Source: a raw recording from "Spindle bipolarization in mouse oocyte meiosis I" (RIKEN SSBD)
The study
The authors ask how the spindle acquires two poles in mammalian oocytes, which lack centrosomes, and what part kinetochores and the antiparallel microtubule crosslinker Prc1 play.

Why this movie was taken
It is one recording from a set with three conditions: control, Prc1 RNAi, and Prc1 RNAi with siRNA-resistant Prc1. By its caption this is the third, a test of whether effects of the RNAi are due to loss of Prc1. It was not selected for what it shows. Left: fluorescence, a maximum projection of 11 confocal planes 4 µm apart, with EGFP-Map4 (microtubules, green) and H2B-mCherry (chromosomes, magenta). Right: transmitted light, middle plane only. 0.119 µm per pixel, field 53 µm, so only part of the oocyte is seen. 180 frames, about 4.99 min apart, 0 to 893.4 min; the stage at time zero is not recorded. Jumps of the whole field are probably re-centring on the chromosomes. Smoothed, gamma 0.8, one fixed contrast per channel for this movie; bleaching uncorrected. 35 frames are missing and black; in the last usable frame the fluorescence panel is black while transmitted light is present, for a reason not stated.

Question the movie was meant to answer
How are microtubules and chromosomes organised over time in this oocyte, and how does this compare with control and with Prc1 RNAi alone?

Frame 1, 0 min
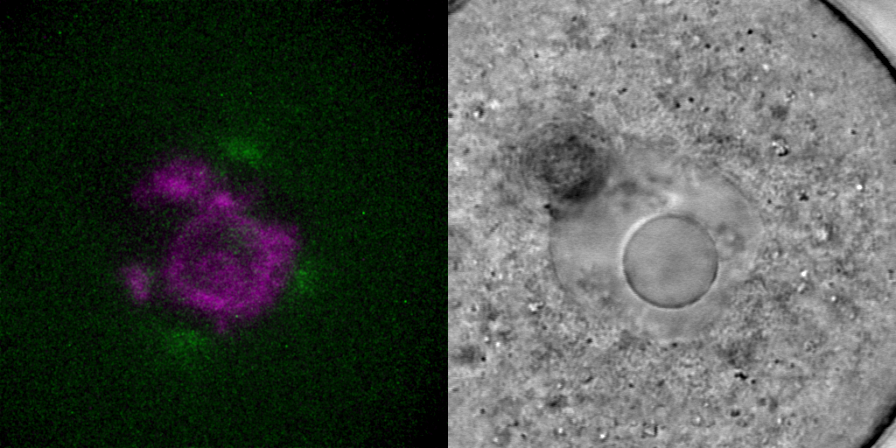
This mouse oocyte is still at the germinal-vesicle stage, its nucleus intact; whether meiosis has already been released from prophase I arrest cannot be told from one frame. Transmitted light shows a smooth nuclear area bounded against granular cytoplasm and holding one large, round nucleolus. A dark, out-of-focus body lies against the nucleus without H2B signal of its own in that place; it is probably a droplet left from injection. H2B-mCherry chromatin wraps the nucleolus as a diffuse ring, with further clumps beside it. This resembles the surrounded-nucleolus state of fully grown oocytes, and no separate condensed bivalents can be resolved yet.

EGFP-Map4, which binds microtubules, is mostly faint in the cytoplasm and dim over the nucleus. Three brighter patches sit around the nuclear periphery; they are probably acentriolar microtubule-organising centres (MTOCs) with short microtubules, although Map4 does not mark MTOCs directly.

Mouse oocytes lack centrioles. In other work, after the envelope breaks down, microtubules grow around the chromosomes into a ball, which motors and crosslinkers then sort into two poles as MTOCs cluster. Prc1 bundles antiparallel microtubules, and the study asks how it works with kinetochores to make the spindle bipolar. By its caption, this oocyte received Prc1 RNAi plus resistant Prc1, so control-like assembly would support a specific RNAi effect. Neither knockdown nor rescue can be judged here: no spindle exists yet and Prc1 is not imaged.

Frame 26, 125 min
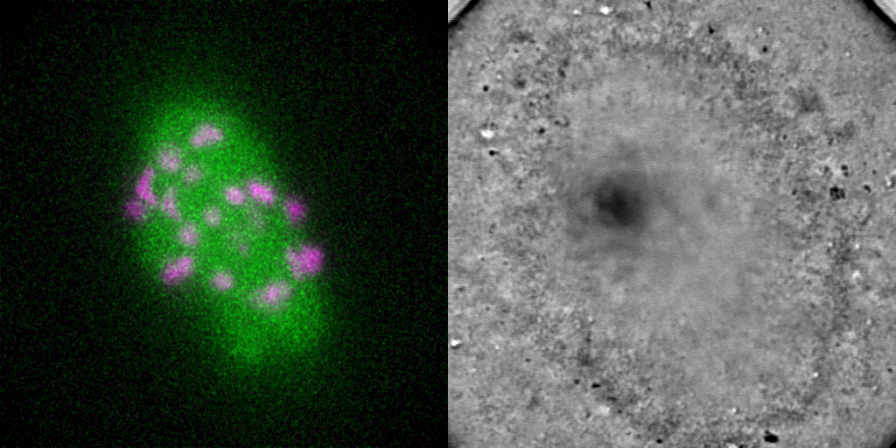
The oocyte has gone through germinal vesicle breakdown and is turning a ball of microtubules into a spindle with an axis. At 20 min the nucleus and nucleolus are still visible, yet the Map4 patches around it have grown, so microtubules were multiplying at its edge before the envelope opened. The nucleolus disappears between 25 and 30 min and the nuclear outline soon after. The patches then merge among condensing chromosomes, and from about 65 to 95 min the Map4 array is a nearly round ball about 25 µm across with chromosomes spread over its surface.

Between 100 and 125 min the ball lengthens from roughly 27 to 33 µm and narrows, with broad, unfocused ends, inside a zone cleared of granules. Many chromosomes lie near its edges in projection, with no metaphase plate. Microtubule-based pushing probably moved them outward, while motors and crosslinkers sorted antiparallel microtubules along one axis.

Elongation shows that an axis is emerging, not that two poles are established. It comes about 95 min after breakdown. The oocyte given Prc1 RNAi alone keeps a round ball for more than four hours after its own breakdown, and the control elongates within about an hour but then rounds up again. Early elongation therefore fits rescue, from one oocyte per condition.

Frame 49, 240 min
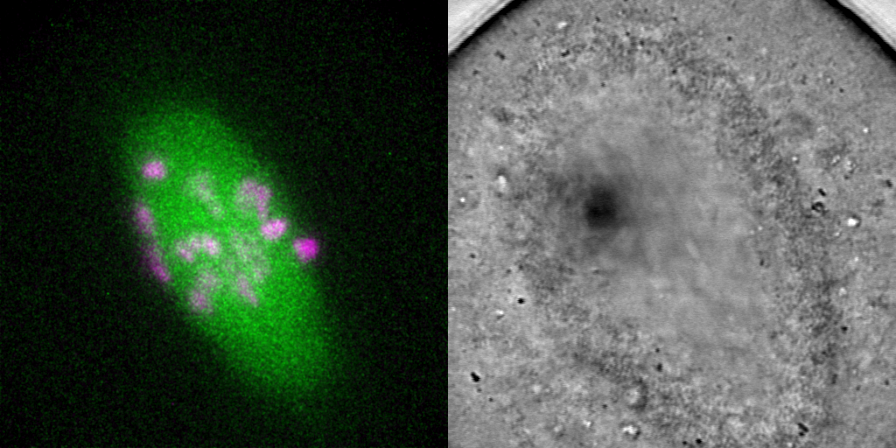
The spindle has become a long bipolar-shaped barrel, and its chromosomes are starting to congress. Most of the lengthening was over by 145 min, taking the Map4 array from roughly 33 to 40 µm in projection. Both ends stay broad, so an axis is established but the poles are not tightly focused.

The chromosomes first remained scattered along this axis. At 200–220 min two sat near one end and one near the other. By 240 min the latter is no longer there and most lie closer to the middle, although one still lags toward the opposite end, some hug the sides and no plate has formed. Some chromatin masses are drawn out along the axis, as expected if microtubules pull bivalents from opposite sides, but attachments are not imaged.

Antiparallel sliding probably lengthened the array before kinetochore- and arm-based forces gathered the chromosomes. Resistant Prc1 may support this order, but rescue still requires comparison with both other conditions.

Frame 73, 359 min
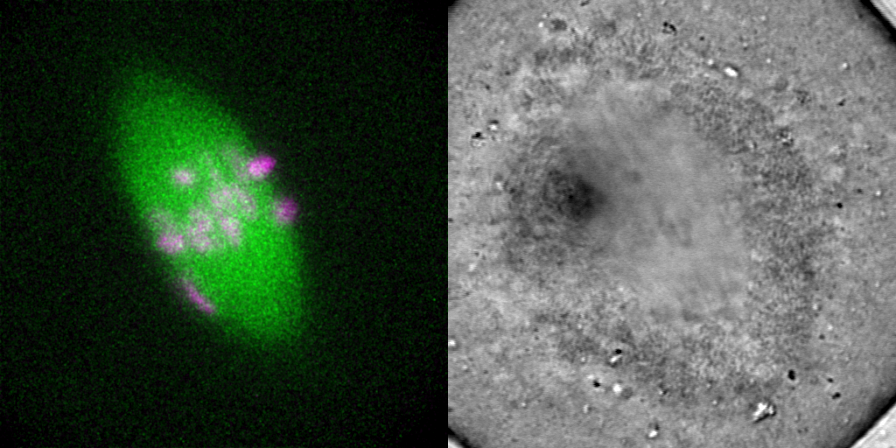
The spindle holds its two-ended form and shortens while the bivalents congress, but alignment is incomplete. From about 41 µm at 220 min the Map4 array falls to about 38 µm by 279 min and 35 µm by 359 min, while its width hardly changes. Inward pull from chromosomes gaining two-sided attachments, or microtubule loss near the poles, probably now outweighs outward sliding; tilt in depth could contribute. The outline has become more lens-shaped, with tapering ends but no sharply focused poles.

The chromosome that lagged toward one end moved inward by 279 min and then stayed short of the middle. By 319 min most of the others had gathered into a loose, oblique central band, and this has tightened only modestly since. An elongated bivalent along the spindle's flank is the exception: by 319 min it lay well toward the opposite end, it was farthest out at 339 min, and it has come partway back. It may be pulled mainly from one pole while its attachments are corrected, but kinetochores are not imaged.

No homologues have separated, consistent with prometaphase I; the spindle checkpoint may still be active. Misaligned bivalents in one oocyte cannot show incomplete rescue, as controls may pass through similar states.

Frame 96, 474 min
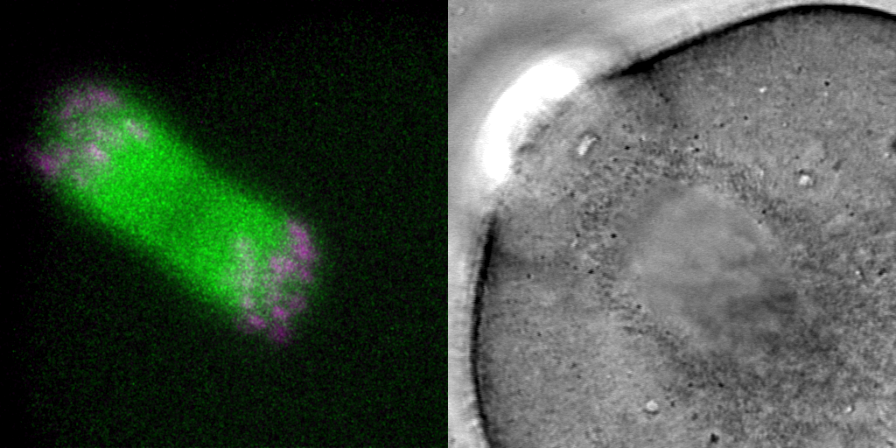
The oocyte has entered anaphase I and is beginning an asymmetric division. By about 414–419 min the wayward flank bivalent had joined the edge of the central band, probably after its attachments were corrected. Meanwhile the spindle moved off-centre, and by 454 min one end lay close to the cortex. In other mouse oocytes, actin drives this migration [PMC4383420].

Chromosomes were still together at 459 min, but by 469 min two sets already lay about 16 µm apart, and by 474 min about 27 µm, with no obvious laggard. Checkpoint silencing, APC/C activation and separase cleavage of arm cohesin probably released the homologues. The Map4 array had shortened to about 34 µm by metaphase; in anaphase it lengthens again to about 37 µm and becomes a narrower cylinder. Most of the early separation is thus travel toward the ends, helped by some spindle elongation. A broad dimmer band crosses its middle, possibly the antiparallel overlap where Prc1 normally acts.

The cortex over the outer set has begun to bulge, probably the first polar body forming; cytokinesis is not complete. Bipolar segregation is compatible with rescue, but equal chromosome numbers cannot be verified.

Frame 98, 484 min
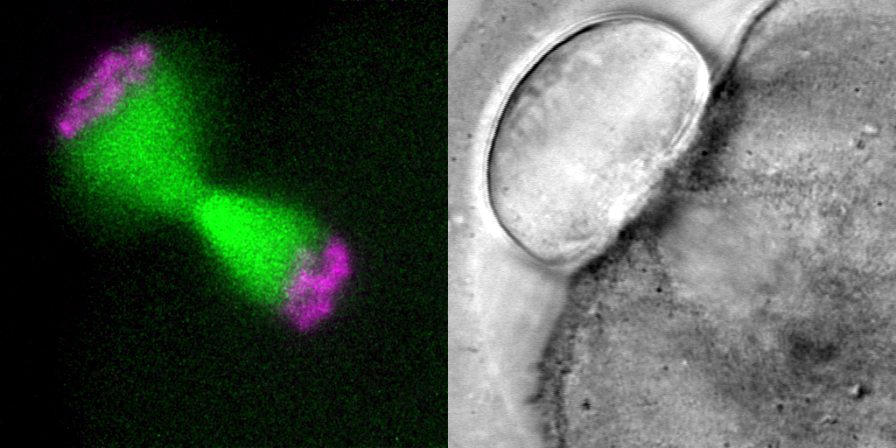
The oocyte is carrying out anaphase B and highly asymmetric cytokinesis within about 10 minutes. The two chromosome sets move from roughly 27 to 32 and then 34 µm apart, while the Map4 array pinches steadily from an 11–12 µm-wide cylinder to a waist of about 7 µm at 479 min and 4 µm at 484 min. A contractile actomyosin ring, probably positioned by RhoA signalling from the central spindle, is likely squeezing the microtubules together as antiparallel sliding pushes the sets apart.

The cortical bulge has become a large, rounded first polar body with a sharp boundary, but microtubules still cross the waist, so abscission is not shown. A thin dim line marks the waist, supporting my guess of a midzone overlap, where crowded crosslinkers could exclude Map4.

Each chromosome set has gathered into a compact plate, with no visible bridge or laggard. The control oocyte divides in the same way, with sets about 31 µm apart across a focused waist. The oocyte given Prc1 RNAi alone stretches its sets to about 38 µm across a long, poorly pinched bridge. A working central spindle here therefore fits functional Prc1, though this is one oocyte per condition and depletion was not measured.

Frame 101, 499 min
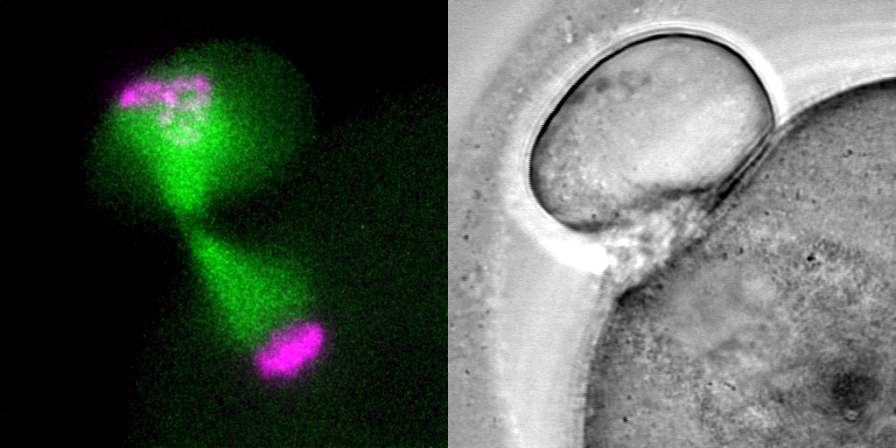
The oocyte has stopped elongating its anaphase spindle and is turning the midzone into a midbody-like bridge. The chromosome sets are about 33 µm apart in projection, no farther than at 484 min, so anaphase B has probably ended; tilt in depth could hide a small change. The ring has kept closing: the two Map4 cones now meet at a waist of about 2 µm at the polar-body neck, half its width at 484 min, and the dim gap between them has deepened. This fits a compacted antiparallel overlap that excludes Map4, but Prc1 is not imaged and abscission is not shown.

The oocyte-side Map4 bundle has lost its bright zone beside the waist, probably because microtubules are depolymerising as Cdk1 activity falls. Bleaching could contribute.

The sets now behave differently. The retained chromosomes have packed into a shorter, denser plate about 9 µm across, whereas the polar-body set has become an irregular cluster, partly turned inward. The whole division axis has also swung, probably as the polar body shifted against the oocyte. Successful late anaphase remains compatible with rescue but does not demonstrate it.

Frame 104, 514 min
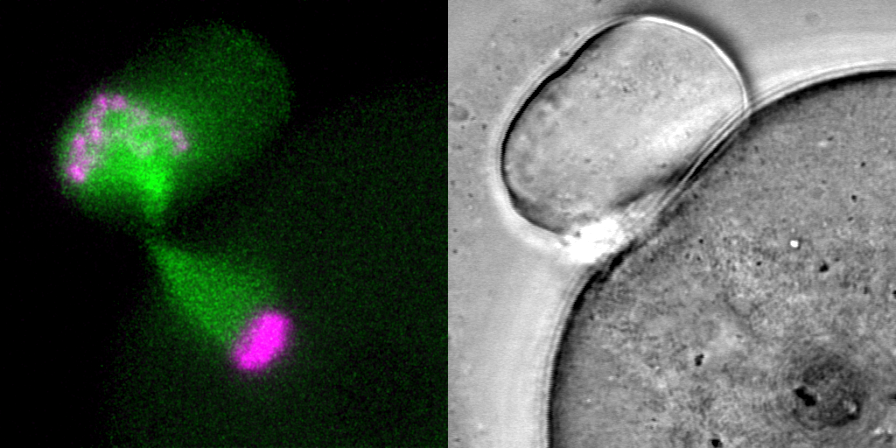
[514 min] The oocyte keeps its half of the late-anaphase spindle steady while the polar-body half swings about the neck. The extruded chromosomes fan into an arc beneath the polar-body cortex at 504 min, lean toward the opposite side at 509 min and swing back by 514 min, with the polar-body microtubules still converging on the neck. Cortical contractions or cytoplasmic flow probably move this half; the cause is not imaged. The spread set, about 13–15 µm across, suggests that the "irregular cluster" at 499 min was partly a tilted view of a splayed, dome-like set.

The retained chromosomes stay in a compact plate about 19 µm from the neck, so the shifting distance between sets reflects swinging, not renewed anaphase. Map4 is weaker in the oocyte cone than near the polar-body neck, suggesting unequal microtubule density. The dim midzone gap persists, consistent with a maturing midbody, but abscission is not shown. Rescue remains untested by this one oocyte.

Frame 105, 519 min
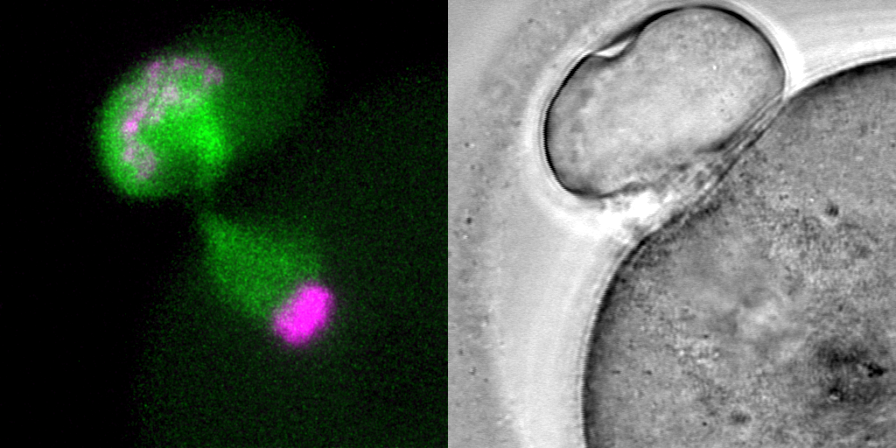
The polar body is reorganising its microtubules, while the oocyte's half-spindle changes little. At 514 min the extruded chromosomes capped the outer side of the Map4 array; now Map4 signal extends past them to the cortex and fills about half of the polar body. The microtubules have probably splayed or grown around the chromosomes. Rotation in depth could add to this overlap and to the weaker H2B signal, so I would not infer chromatin loss or decondensation.

The brightest polar-body microtubules now lie farther from the neck, and only a narrow, dim bridge joins the two halves. This fits a thinning midbody, but abscission is not shown. The polar body's outer surface still has a local indentation, consistent with uneven cortical contraction.

The retained chromosomes stay in a compact plate about 17–18 µm from the neck. Their Map4 cone bows slightly outward, perhaps as its microtubules lose tension, but there is no second pole and thus no metaphase II spindle yet. Nothing new bears on rescue.

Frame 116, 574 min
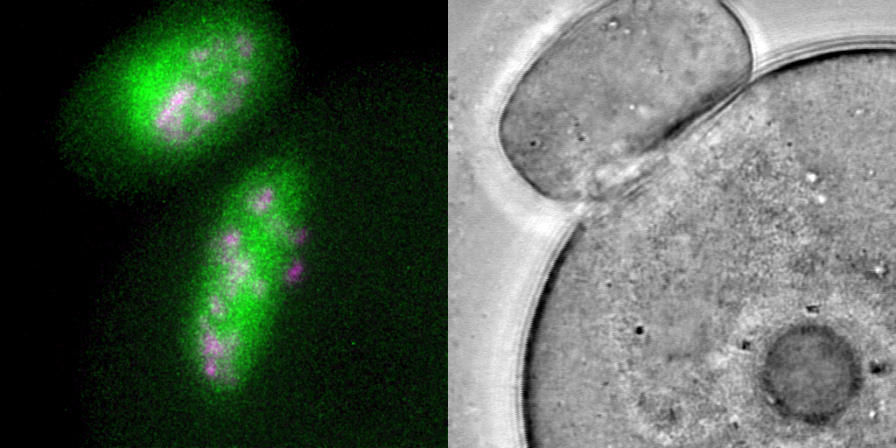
The oocyte has dismantled its meiosis I half-spindle and is building a meiosis II spindle on a new axis, without first forming a nucleus. By 539 min its Map4 cone has faded and the bridge has a clear gap; by 554 min no Map4 links the two halves, though this shows loss of microtubules, not abscission. The bowing at 519 min was probably early disassembly.

Between 539 and 554 min the retained chromosome plate turns by about 20° and begins to spread. From 554 min Map4 brightens around it, and the array forms along the length of the plate rather than across it, at 65–70° to the old half-spindle. It lengthens from about 20 µm at 564 min to about 29 µm at 574 min, and the packed plate loosens into separate chromosomes strung along it, with two at one flank. Microtubules thus seem to assemble around chromatin afresh instead of reusing the old pole. Cyclin B–Cdk1 activity is probably rising again, with motors and crosslinkers elongating the array. Its ends stay broad, so bipolarity is not established.

Polar-body microtubules also intensify and its chromosomes scatter. The smooth round body deep in the oocyte lacks H2B, so it is not a nucleus; it is probably the dark body that lay beside the nucleus at the start, an injection droplet. Rescue remains unjudged.

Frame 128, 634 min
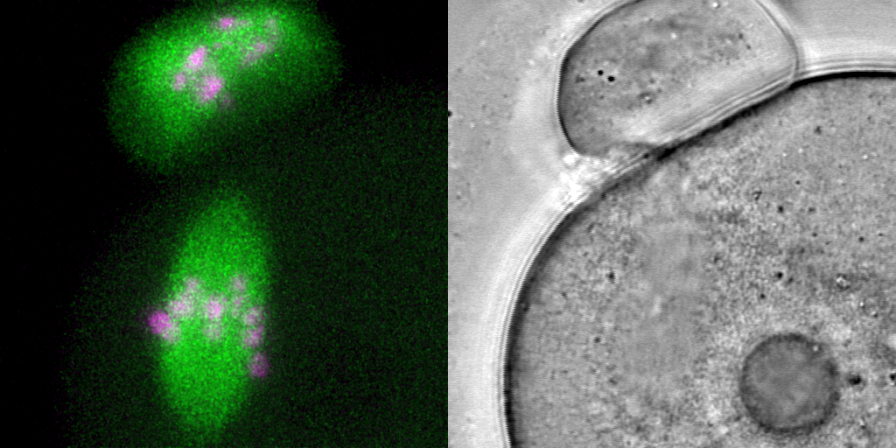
The oocyte has given its meiosis II spindle two ends and gathered its chromosomes between them. Map4 shows the array peaking at about 35 µm long at 584 min, then shortening to about 30 µm and widening to 13 µm by 614 min, as both ends taper. Antiparallel sliding probably dominated first, before inward forces and kinetochore attachments balanced it; tilt could contribute. Over the hour the spindle axis also opens by about 20° from the polar-body contact, partly because the polar body shifts round the oocyte surface.

Chromosomes spread along the array at 584 min form an oblique central band by 614 min, much faster than in meiosis I. Two-sided kinetochore pulling on sister chromatids probably drives this. The band has since loosened slightly, and chromosomes at both flanks protrude beyond the Map4 signal, so this is an imperfect metaphase II-like state. Sister separation is not visible; Emi2-dependent arrest would be expected, but is not yet shown.

The polar body's Map4 becomes more diffuse while its condensed chromosomes regroup into clumps, suggesting failing microtubule organisation. Bipolarity fits rescue, but residual Prc1 or Prc1-independent assembly could also explain it.

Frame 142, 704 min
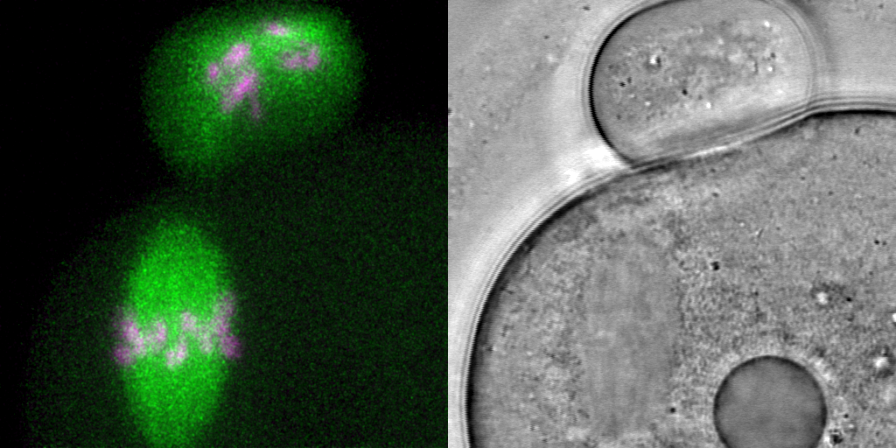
The oocyte is holding a metaphase II-like spindle and tidying its plate, without starting anaphase. The chromosome trailing on one flank at 634 min was about 7 µm from the band at 644 min but close to it by 659 min, so the earlier loosening was temporary. Others then step briefly out of line, one on the opposite flank at 669 min and a two-lobed one toward the polar body at 679 min, and return. Attachment correction and oscillating kinetochore pulling probably explain these moves. The band thus narrows along the axis from about 12 to 8–9 µm.

The Map4 array widens only slightly, to about 14 µm; its far end reaches the field edge, so length cannot be compared. The angle between spindle and polar-body contact keeps opening, by another 10–15°, as the polar body settles farther round the oocyte and the spindle axis turns a few degrees the other way. Sisters stay together, as Emi2-mediated APC/C inhibition would predict, though permanent arrest is unproven.

The polar body keeps diffuse Map4 and condensed clumps, with no organised spindle. Stable bipolarity and alignment fit rescue but do not prove it.

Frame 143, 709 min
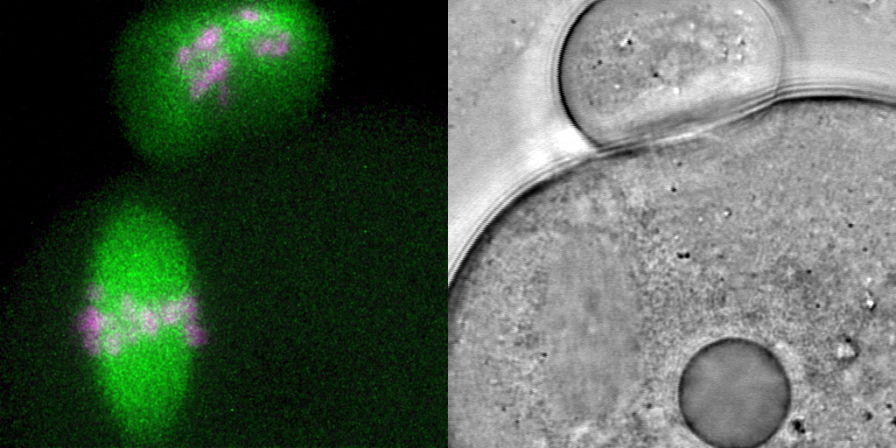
The oocyte keeps its metaphase II-like spindle in balance while individual chromosomes continue to shift within the plate. A small H2B mass on one flank now sits about 3–4 µm from its neighbours toward the polar body, while the chromosomes in the middle have come into a straighter line. Sister kinetochores are probably still being pulled unequally from the two sides as attachments are adjusted, although a chromosome rotating into view from another depth could look similar. The band as a whole still spans about 8–9 µm along the axis, so this is local movement, not the start of anaphase.

With the field shifted, nearly the whole Map4 array is visible: it tapers at both ends and is roughly 28–29 µm long, close to the 30 µm at 614 min. Its length therefore appears to have changed little, as expected if outward sliding and inward forces balance. The polar body shows no clear reorganisation, and rescue remains unjudged.

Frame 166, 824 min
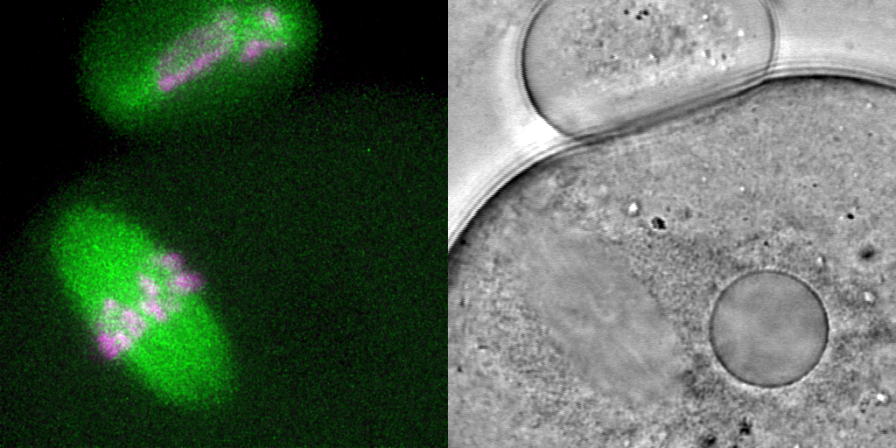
The oocyte is still holding a metaphase II-like spindle, and the spindle keeps turning inside it. After 729 min the Map4 array swings by about 36°, fairly steadily, while the polar-body contact no longer changes direction. The earlier widening of the angle could be put down partly to the polar body shifting; this part is movement of the spindle or of the oocyte's contents. The end near the cortex shifts away from the polar body, bringing the axis close to perpendicular to the nearest cortex in projection. The smooth inclusion shifts in the same sense, so cytoplasmic flow, probably actin-driven, may carry both, though rolling of the oocyte could contribute.

Array length stays near 28–29 µm. Chromosomes step toward the cortical end at 749 and 804 min but are back in a compact band by 824 min. With no sister separation for over 200 min after alignment, Emi2-dependent arrest looks more likely.

In the polar body, the larger clump hollows from about 724–739 min and becomes a straight H2B bar, about 9 µm long, edging a paler H2B area. This may be chromatin flattening or partly decondensing; a nucleus is not shown. Long-lasting bipolarity remains compatible with rescue, but not proof of it.

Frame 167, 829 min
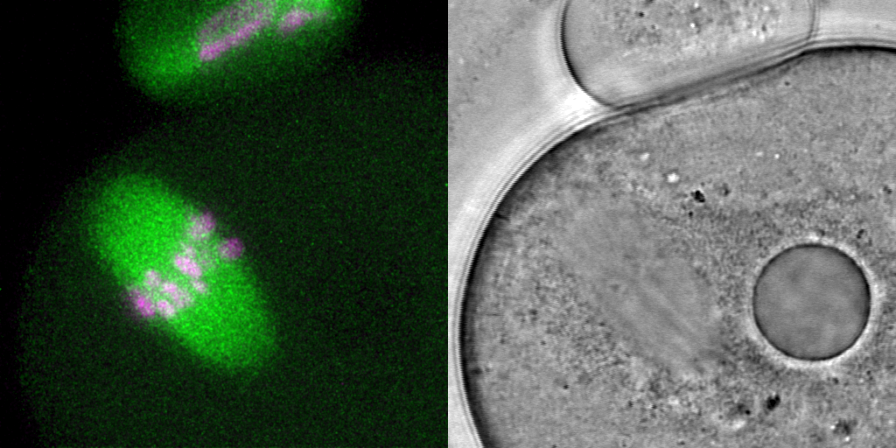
The oocyte keeps its metaphase II-like spindle bipolar and about 28–30 µm long while a few chromosomes shift within the plate. On the flank facing the smooth inclusion, two H2B masses move from roughly 3 to 4–4.5 µm apart, mostly along the spindle axis. The one farther from the cortex rounds up and now sits at the very edge of the Map4 array. Unequal kinetochore pulling probably moves them, as in earlier excursions, though rotation in depth could contribute. Separation of one sister pair cannot be excluded, but the other chromosomes stay in the band, so anaphase has not begun.

In transmitted light, fine striations along the spindle's inner half, already present more faintly over the previous hour, look a little clearer, consistent with aligned microtubule bundles in better focus. The spindle and inclusion shift together with the whole field, leaving little sign of further turning. The cortex near the spindle end remains smooth, without a second polar-body bulge, as expected if arrest persists. Rescue remains unjudged.

